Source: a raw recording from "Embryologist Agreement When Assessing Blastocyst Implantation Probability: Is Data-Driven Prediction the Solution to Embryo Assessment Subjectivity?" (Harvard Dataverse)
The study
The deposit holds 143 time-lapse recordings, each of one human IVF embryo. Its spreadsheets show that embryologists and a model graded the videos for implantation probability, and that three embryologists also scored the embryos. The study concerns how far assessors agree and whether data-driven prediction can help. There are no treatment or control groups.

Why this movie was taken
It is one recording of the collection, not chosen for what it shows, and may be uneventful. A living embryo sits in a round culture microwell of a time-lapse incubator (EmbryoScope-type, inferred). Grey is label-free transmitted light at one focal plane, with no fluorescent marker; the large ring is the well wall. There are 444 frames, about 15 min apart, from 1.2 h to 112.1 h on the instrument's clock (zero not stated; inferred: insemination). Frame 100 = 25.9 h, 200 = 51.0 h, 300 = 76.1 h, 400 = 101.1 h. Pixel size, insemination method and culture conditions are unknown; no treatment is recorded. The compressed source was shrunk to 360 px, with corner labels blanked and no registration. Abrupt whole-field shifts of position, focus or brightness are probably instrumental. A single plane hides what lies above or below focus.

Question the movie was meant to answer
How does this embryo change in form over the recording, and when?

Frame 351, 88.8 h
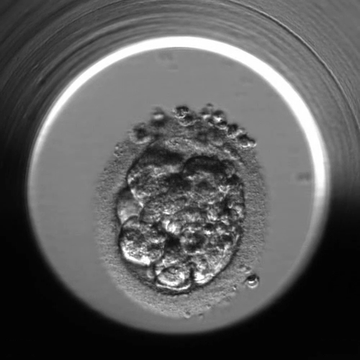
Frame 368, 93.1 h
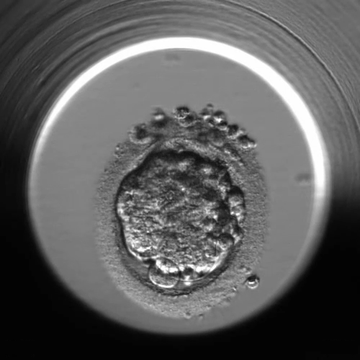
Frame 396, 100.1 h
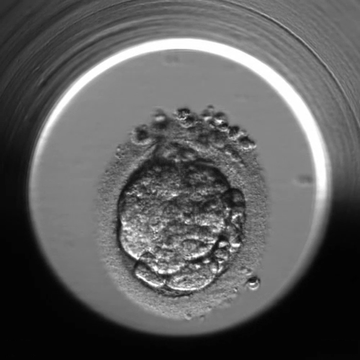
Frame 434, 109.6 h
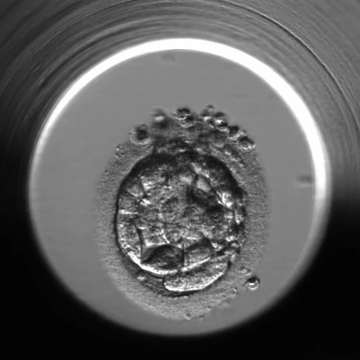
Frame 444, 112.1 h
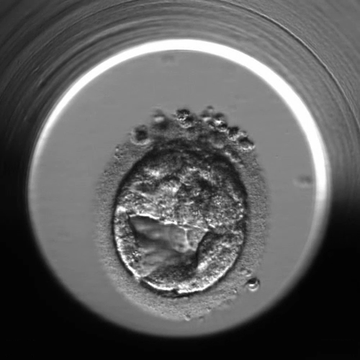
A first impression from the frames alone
A broad excluded body enlarges from a thin crescent, then occupies the place of a thick wedge of blastocyst wall. Seen: a thin outline lies along the mass near 93.1 to 93.3 h, a broad finely granular body is there at 99.3 to 105.6 h, it is a flattened crescent at 109.6 h, and at 112.1 h a thick granular wedge of wall lies in the same sector with little boundary. Inference: a blastomere may be left out during compaction and later rejoin the epithelium as trophectoderm, which would mean exclusion is not always final. It could equally be a dead or fragment body pressed flat, and its apparent growth could be a cell sliding into the focal plane.

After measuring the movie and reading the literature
Left-out body is squeezed onto blastocyst wall
In one human embryo, a cell-sized body left outside the compacted mass widens to fill a gap and is then pressed against the embryo's wall as the cavity swells; most of the border between them fades, but whether the body rejoined the embryo cannot be told.

Three tests would decide whether this body rejoined the embryo: another focal plane, a nuclear or junction marker, and later frames. None can be run here, and the control I could run is only weakly in favour of my reading.

What is seen, in one embryo: as it compacts, something stays out. A thin outline lies between mass and zona, away from the cumulus, by about 90.6-91.3 h, and is a crescent with bright granules by 93 h. It becomes a broad, finely granular body beside a separate small sphere, and in the last hour and a half is squeezed into the blastocyst's outline. The reader's sequence is real.

Its enlargement is less than it looks. The outer rim soon reaches the zona; the inner border follows the morula as it retreats and returns. Traced section area rises from about 660 to 1100-1600 px2 and falls back to 1085. Filling a gap and sliding into the single plane explain this without growth.

The ending is the interesting part. The step between body and wall is 133-185 grey levels until 110.6 h and 35 at 112.1 h, while the outer rim stays at 157-167. A sector with no excluded body gives 41-77, so most of the border has fallen to background, and not by defocus. It fades from one end to the other; at the last frame 3-4 of 10 normals are still stepped, with a streak in the wedge and a notch at its end. The inner wall cell was there beforehand, so the wedge is body plus wall. A dark cavity appearing behind the body also lowers the step, and one compressed, shrunken plane could hide a thin gap.

Does pressing alone do this? Fragments pressed by the same expansion looked to the eye as though they lost their outlines, but measured, those of this embryo lost only about a quarter of their contrast and those in JRHE_458 kept theirs. That counts against a simple pressing account, though the geometry differs. The same event was seen in 0 of 3 other movies.

I favour an excluded cell or large fragment pressed flat (65%), over rejoining (20%) and never having been detached out of plane (12%). Bovine work shows that cells outside an expanded blastocyst are hard to see, and the nearest paper suggests that excluded human blastomeres are compressed against the zona and smooth the apparent trophectoderm. Partial compaction is common, 319 of 835 blastocysts in one series. What remains is one traced example of a known kind. No report of a rejoining blastomere was found, but only open papers were searched and the source paper was not available.

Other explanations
1. True rejoining of the wall as trophectoderm: 20%. For: border lost progressively along the contact to background level, smooth joint outer contour, greater loss than in fragment controls. Against: residual streak, notch and 3-4 of 10 normals stepped at 444; dark cavity behind lowers the step; movie ends. Needs later frames or collapse, other planes, E-cadherin/ZO-1.
2. Always connected to the mass out of plane, never truly excluded: 12%. For: inner border indistinct at 385-399 and about 417-419. Against: clear dark gap at 403-415 and 423-438.
3. Instrument artefact: under 3%; drift and sharpness stable, rim contrast constant.
Side question, compatible with all: early enlargement mainly from sliding into the plane and space-filling rather than volume gain, about 80%; single-plane imaging could produce it.
Projection/excerpting: no projection or averaging of the raw data; but one focal plane, compression and shrinking from 500 to 360 px could hide a thin residual gap, so these could produce part of the fading. They could not produce the exclusion itself.

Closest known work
Nearest: PMC13059644 (opened): human time-lapse blastocysts; discussion says excluded blastomeres may be compressed against the zona, giving a smoother trophectoderm appearance. Same situation; a suggestion, with no frame-by-frame trace of one body in the passages read. What is left as new is only this one traced, measured example.
PMC7813684 (opened): bovine; >42% of expanded blastocysts had perivitelline cells or fragments, hard to see before mechanical removal; 37% of extruded cells TUNEL-negative. Same masking, other species, end-point.
PMC9883889 (opened): defines excluded blastomeres as not included in the blastocyst; rejoining not described in the passages read.
PMC10772106 (opened): 319 of 835 blastocysts came from partially compacted morulae; the event is common.
PMC10310642 (opened): arrested cells/debris left in the zona after hatching; a known later fate.
PMC10875028 (opened): review; excluded blastomeres chaotic, E-cadherin altered; fragments can be reabsorbed by blastomeres.
PMC8836137 (opened): review; extruded cells unable to flatten and make tight contacts. This body did flatten, which differs, though passive pressing would do it.
PMC13124717 (opened): partial compaction and live birth; no reintegration in passages read.
No search hit reported an excluded human blastomere rejoining trophectoderm; open-access only.

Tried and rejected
Defocus as cause of boundary loss: rejected. Fixed-position interface profile: replaced by rim-anchored normals because the body shifts. Steady growth: rejected, area falls after 417, and the 417 peak may include overlapping mass. Body identical to the small sphere seen earlier at the pole: rejected, both visible side by side at 369-415. My own first argument, that fragments elsewhere lose their borders in the same way: measured and only partly upheld; flank beads fell about a quarter, JRHE fragments did not vanish, so I lowered the pressing explanation and raised rejoining.

